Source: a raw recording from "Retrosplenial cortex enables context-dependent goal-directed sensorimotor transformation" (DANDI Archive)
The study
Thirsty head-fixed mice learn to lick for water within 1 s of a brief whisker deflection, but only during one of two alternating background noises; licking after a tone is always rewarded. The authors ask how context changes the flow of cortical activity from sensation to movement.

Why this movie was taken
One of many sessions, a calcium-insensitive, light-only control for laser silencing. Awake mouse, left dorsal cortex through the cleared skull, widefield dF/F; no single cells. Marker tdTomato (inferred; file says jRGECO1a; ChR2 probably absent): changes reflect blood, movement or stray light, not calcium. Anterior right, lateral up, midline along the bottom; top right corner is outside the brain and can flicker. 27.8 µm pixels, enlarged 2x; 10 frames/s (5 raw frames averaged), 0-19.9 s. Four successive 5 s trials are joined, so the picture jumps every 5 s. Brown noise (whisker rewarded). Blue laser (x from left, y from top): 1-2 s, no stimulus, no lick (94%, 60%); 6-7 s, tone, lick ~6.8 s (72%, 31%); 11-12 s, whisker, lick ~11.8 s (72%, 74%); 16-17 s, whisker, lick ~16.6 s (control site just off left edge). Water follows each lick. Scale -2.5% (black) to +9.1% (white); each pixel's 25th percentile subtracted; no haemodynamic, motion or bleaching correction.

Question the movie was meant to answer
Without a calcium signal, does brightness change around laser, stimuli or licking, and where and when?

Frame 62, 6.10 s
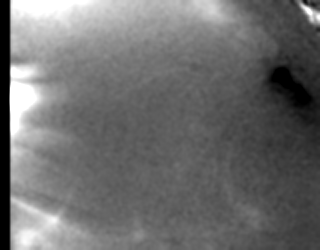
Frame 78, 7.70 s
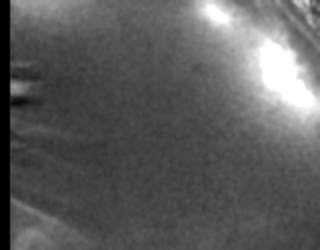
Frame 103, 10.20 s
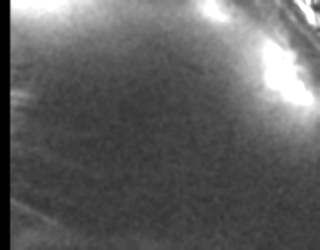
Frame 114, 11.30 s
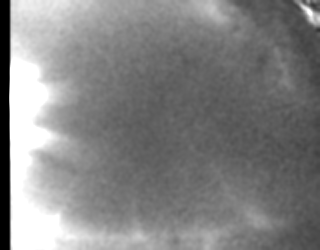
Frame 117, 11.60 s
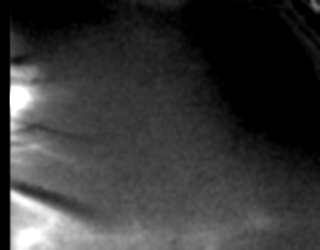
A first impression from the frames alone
The anterolateral patch flips sign in place with a similar outline, unlike an edge sliding sideways. Seen: the dark core at 6.1, 16.4 and 18.9 s has nearly the elongated, irregular outline and position of the bright core just before (6.0, 15.9, 18.7 s). A smooth halo changes with it, and no bright/dark pair appears at the core like those at the posterior vessels. Established: sideways movement across a brightness gradient tends to give paired bright and dark flanks, whereas a change in light or height scales a fixed pattern, and scattering in tissue blurs it. Inference: this part may not be brain sliding. Light or fluorescence at the border could be modulated by jaw or temporalis muscle, skin, eyelid or orbit, with scattered light making the halo. The notes favoured brain or tissue displacement throughout. If so, image registration would not remove it.

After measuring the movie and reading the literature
Brain-edge glow dims during movement, without visible sliding
In control mice whose red label does not report brain activity, a bright patch at the front outer edge of the picture repeatedly dims and recovers in place, so it is very probably a movement signal, but its fixed shape does not show whether tissue slid, changed height or changed in brightness.

This control mouse carries a red protein that does not report calcium, so a bright patch at the front outer border that collapses when the animal responds is not neuronal firing. I asked whether it flips in place, and whether that rules out sliding brain. The decisive tests, registering raw frames and comparing jaw and eye video, cannot be run on this clipped movie.

The first part mostly holds. The core falls from 8.6% to -1.4% between 6.0 and 6.1 s, with similar falls at 16.4 and 18.8 s. In this movie 43 of 46 large steps have one sign across the core, while a posterior vessel reverses sign in 21 of 46. Over five tdTomato movies from three mice the count is 114 of 120. Two corrections: the 6.0 s frame is too saturated for outlines to be compared, and zero is each pixel's 25th percentile, so 'flips sign' means only 'drops from a quiet level'. The reversal of pattern was weak in the no-laser movie (median r -0.20).

The second part does not follow. A vessel is a line and gives paired flanks when it moves. The brain margin is probably a step, which gives one band, in place, with one sign. A simulated sliding edge reproduced 98% rank-1 variance and matched outlines. A gradient test on the real maps is also compatible with displacement, and in the main movie the opposite corner brightens as the core dims (r -0.77).

There is better evidence that the source is local. Frame-to-frame changes in vessels far away predict the opposite corner in five of five tdTomato movies (R2 0.44-0.78) but hardly the patch (at most 0.16). Against this, slower levels of the patch were predicted in two of five, and local sliding at the front edge would escape the test. In three of three stimulus trials the lateral border lags the core. Approximate atlas positions put the core outside cortex, near orbit or jaw muscle (inference). The single jRGECO1a movie has no such step, but that mouse did not lick.

One untested idea: the paper's tdTomato mice are PV-Cre x Ai9, and parvalbumin is abundant in fast-twitch muscle (abstract). Red facial muscle could make the control itself prone to movement signals. Muscle labelling was not shown, and this mouse's line is inferred.

The passages I read do not report the patch; the control figure's caption addresses only missing sensory responses. The nearest paper opened reports positive frontal signals in tdTomato mice, not this patch. I judge it an ordinary movement artefact of unresolved source.

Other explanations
1. Displacement (rigid or local) across a monotonic border: about 40% as main cause, NOT excluded. A simulated sliding edge gives 98.3% rank-1 variance, 100% one sign and dark/bright r -0.97; a simulated thin line gives 53% one sign. So the reader's main argument separates lines from edges, not sliding from brightness change. Gradient-consistency test: curl ratio 0.35 against 0.71-0.74 for flipped maps, compatible with displacement, driven partly by vessels. Against: far-field prediction fails for frame-to-frame changes; the core's second component does not match a perpendicular derivative (r 0.07) but resembles the core (-0.61), which clipping could cause.
2. Tilt or height change of the whole brain: about 25%, overlapping rival 1. For: opposite signs at opposite borders. Against: lateral lag in 3/3 trials; core and opposite corner nearly uncorrelated frame to frame in two tdTomato movies (-0.02, -0.11).
3. Blue laser: under 3% as direct light, since it occurs in the no-laser movie and outside laser periods. A startle or blink to the laser is not excluded.
4. Blood volume: under 5%; up to 10% in 0.1 s is too fast (established knowledge).
5. Processing: clipping and percentile subtraction create the apparent sign reversal and hide core outlines; 5-frame averaging and 0.8 px smoothing could blur a brief or very narrow flank. Trial joins were excluded from a check. None of these could produce the large within-trial changes.

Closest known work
Nearest opened: PMC8285666 (passages). Same laboratory; tdTomato control (VIP-Cre x Ai9) in a whisker-to-lick task; positive signals in midline and frontal regions, smaller than in indicator mice, treated as intrinsic optical signals. Same: task-linked calcium-independent frontal change. Differs: positive, averaged, cortical; no dimming border patch and no source test. What is left as new: only the single-trial description of this border artefact.
PMC6953699 (abstract only): temporalis movement gives artefacts in human fNIRS; different mechanism (optode-skin motion).
PMC9518861 (abstract only): motion changes intensity in activity-independent fluorophores; general principle.
PMC12119086 (abstract only): GFP widefield signals from haemodynamic occlusion; different cause.
PMC3441610 (abstract only): parvalbumin in fast-twitch muscle; bears on the PV-Cre line. PMC10838283 (opened at passages): PV-Cre/tdTomato specificity; no muscle passage found. PMC8324299 (opened at passages): no matching artefact found.

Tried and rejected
Outline comparison by thresholded centroid: limited by clipping. Raw baseline map and registration: not possible with clipped dF/F; a curl test was used instead and is only suggestive. One-sign fraction on the real posterior vessel window failed as a control (100% one sign because a broad change dominates), so perpendicular profiles replaced it. Level-based far-field prediction was unstable between trials, so frame-to-frame prediction with shift nulls was added. Search for an opposite-signed flank outside the core: no unsaturated corner pixel correlates below -0.01. Bright/dark correlation as a signature: rejected as non-specific, since calcium cortex and a simulated edge both give it.

